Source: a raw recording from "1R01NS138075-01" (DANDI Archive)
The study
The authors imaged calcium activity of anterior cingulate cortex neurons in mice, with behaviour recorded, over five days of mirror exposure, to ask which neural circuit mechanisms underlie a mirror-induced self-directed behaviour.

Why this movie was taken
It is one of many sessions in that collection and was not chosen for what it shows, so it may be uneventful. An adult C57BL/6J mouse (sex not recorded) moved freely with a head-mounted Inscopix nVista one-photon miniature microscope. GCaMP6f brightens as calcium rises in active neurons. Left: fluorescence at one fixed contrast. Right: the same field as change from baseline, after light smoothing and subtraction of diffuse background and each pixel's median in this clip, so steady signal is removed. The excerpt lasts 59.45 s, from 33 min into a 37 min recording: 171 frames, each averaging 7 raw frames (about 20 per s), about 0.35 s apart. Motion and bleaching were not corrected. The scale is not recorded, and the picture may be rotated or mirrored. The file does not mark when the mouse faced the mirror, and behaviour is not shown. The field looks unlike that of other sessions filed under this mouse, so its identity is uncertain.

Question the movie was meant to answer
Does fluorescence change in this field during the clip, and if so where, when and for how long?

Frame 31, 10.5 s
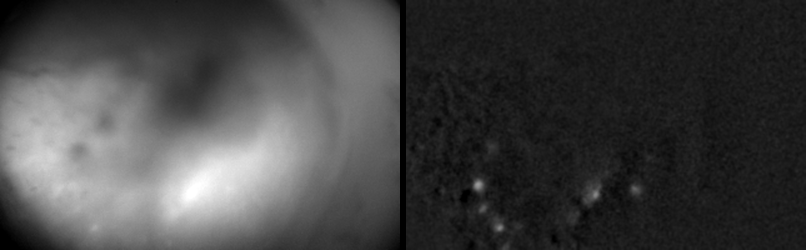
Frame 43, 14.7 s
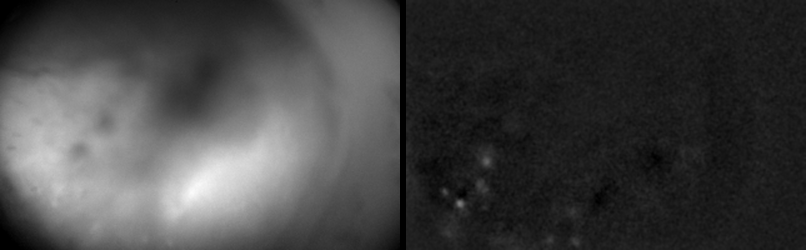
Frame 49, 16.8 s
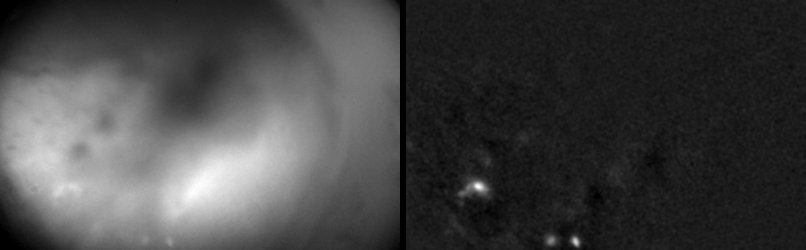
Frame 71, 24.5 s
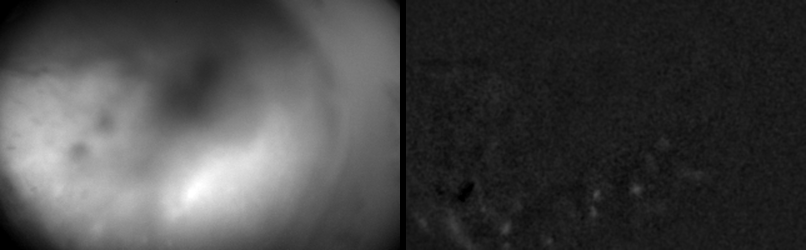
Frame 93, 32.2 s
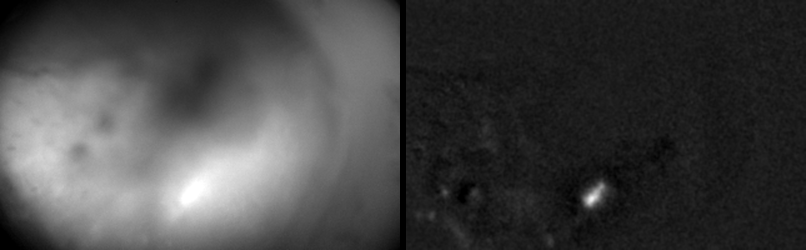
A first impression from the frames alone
Four widely separated sources are active together near 10-13 s and again near 56-58 s: a candidate reactivated ensemble. Seen: a small source at the bottom of the cluster peaks at 10.1-10.5 s and is bright again in the same place at 56.0 s. A lone spot far beyond the glow appears at 11.9 s and again, in the same place, at 56.0 s. A compact glow source is lit at 10.1-11.9 s and again by 57.7 s. The round soma climbs from 11.9 s and surges by 56.7 s. The notes never linked these two episodes. Known: cortical neurons can fire in recurring groups. Inference: one loosely timed group may have been recruited twice, 45 s apart, across the field. The order within the two episodes is not identical, the glow source is also active near 24.5 s, and the soma fires at 47-51 s without the lone spot being evident in the sampled frames. Two repeats among many sources could be chance. Tissue movement is also present in parts of both episodes.

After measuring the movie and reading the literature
Four brain-cell sources coincide twice, possibly by chance
Four separate spots in a mouse's brain recording lit up within about three seconds of each other on two occasions 45 seconds apart, but with so many active spots and only two repeats, this one-minute clip cannot tell a real group from coincidence.

The deciding tests, counting joint events over the whole 37 min session and aligning them to behaviour, cannot be run here. Within the minute supplied, the observation holds and its meaning stays open.

Four separated points of light brighten in both named episodes, at about 9-13 s and 55-58 s: a source at the bottom of the cluster (A), a lone spot near the rim (B), a compact source in the glow (C) and a round soma (D). All four start within 3.1 s, at frames 27-35 and 158-162. They rise and decay in fixed compact places. Movement stays under 0.7 px and correcting it hardly changes the traces; B is the same 7-8 px spot each time. These are calcium-like transients; that they are neurons is inference.

The details loosen the grouping. B and C start within a frame of each other both times, but A leads B by about 2.8 s in one episode and is simultaneous in the other. D's rises are uncorrelated with the rest. Half of C's eight and D's four onsets, and at least one of B's, fall outside the episodes. Frames average 0.35 s, so 'same frame' is not synchrony.

Is it more than coincidence? For these four, independent sliding gives two joint events in 0.04% of trials, but they were chosen because they coincided. Among 23 repeatedly active sources, about 77% of shuffled clips contain some such set; this clip has eight against about three expected, P 0.07-0.09. Neither episode is unusually busy, and triples starting together once are as common as in shuffles.

Other results go against pure chance. Well-separated quadruples exceed shuffles (P=0.0125, a limit set afterwards). A, B and C correlate pairwise. Distant pairs with correlated rises number 21 against 10 expected (P=0.002). Some shared drive in the field is therefore likely, though movement correlates weakly with onsets and could contribute. The null is also weak: a planted four-by-two group is found only 20% of the time. With a distance limit, two of five other movies show an excess.

The nearest paper opened shows recurring cortical ensembles in visual cortex above the same shuffle null. Selecting patterns afterwards is a recognised hazard, and ACC correlations can follow behaviour. Only the mirror setting would be new, and the dataset record says nothing on it. Verdict: a real double coincidence, about even odds of chance, with partial shared drive of A, B and C the main rival; cause untested.

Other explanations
1. Loose shared recruitment of A, B and C, not D, by one input or behaviour: about 33%. For: B-C within one frame twice (pair P=0.012), pairwise rise correlations, field-wide excess of correlated distant pairs. Against: A-B-C coincide tightly only once; six tight pairs in the clip versus 3.0 expected, P=0.085; behaviour is not shown.
2. True four-source ensemble recruited twice: about 12%. For: named-four P=0.0004. Against: D unrelated in trace correlations, order not preserved, half of C's and D's onsets fall outside, search-corrected test not significant.
3. Tissue movement or focus creating the joint brightening: about 4%. For: onsets across the field correlate weakly with movement (r=0.14, P=0.04); A and C correlate 0.36 and 0.43 with x shift. Against: shifts under 0.7 px, traces unchanged by correction, compact footprint, and movement at A and B onsets near or below the clip median. Behaviour-linked firing would also give such correlations.
4. Crosstalk between the sources: under 1% for A, B and C (116-247 px apart); A-D 47 px. D overlaps a bright neighbour near (54,195), so its small late events are uncertain.

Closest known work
Nearest: PMC8376248 (passages opened), Long-term stability of cortical ensembles. Same: recurring coactive cortical groups, tested with circular shifts. Differs: visual cortex, two-photon, tracked over weeks, and real data exceed shuffles (2.8 versus 0.8 stable ensembles). What would be left as new is only place and setting: ACC of a freely moving mouse in mirror exposure, and that is not established here.
PMC3805944 (passages opened): testing individual patterns creates many false positives; test pattern size and count against surrogates. Same statistical problem; spike trains, not calcium imaging.
PMC10942583 (passages opened): miniscope imaging of mouse ACC in social behaviour; cerebellum-ACC correlations appear largely driven by social interactions, which makes shared behavioural drive plausible. No mirror; no repeated four-cell groups in the passages read.
PMC6262979 (abstract only): reliably identifying assemblies in calcium data is hard.
PMC9960446 (abstract only): mPFC ensembles in visual perceptual learning.

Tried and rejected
- Needed but impossible here: joint-event counts over the full 37 min and alignment to behaviour video (neither is available).
- First registration call failed on an argument; replaced by a least-squares estimator tested on a known shift.
- Displacement as the cause of these four: rejected.
- Field-wide burst as the cause: rejected.
- Windows of 6 and 12 frames: no search-corrected significance.
- Any triple recurring twice: 21 versus 15.2 (P=0.22); at least 45 px apart 15 versus 6.2 (P=0.05); at least 100 px apart 2 versus 0.66 (P=0.16).
- The extreme tight pair, (257,160) and (251,233), shares three onsets, but the maximum-pair test gives P=0.07.
- Planted controls: groups of six or more always found, four-by-two found 20% of the time.
- Processing: clip-median and background subtraction are not the source, since the motion-corrected left panel gives the same traces. Averaging 7 raw frames limits timing to about 0.35 s, so 'same frame' is not synchrony. A 59 s excerpt makes two repeats the most that could be judged.

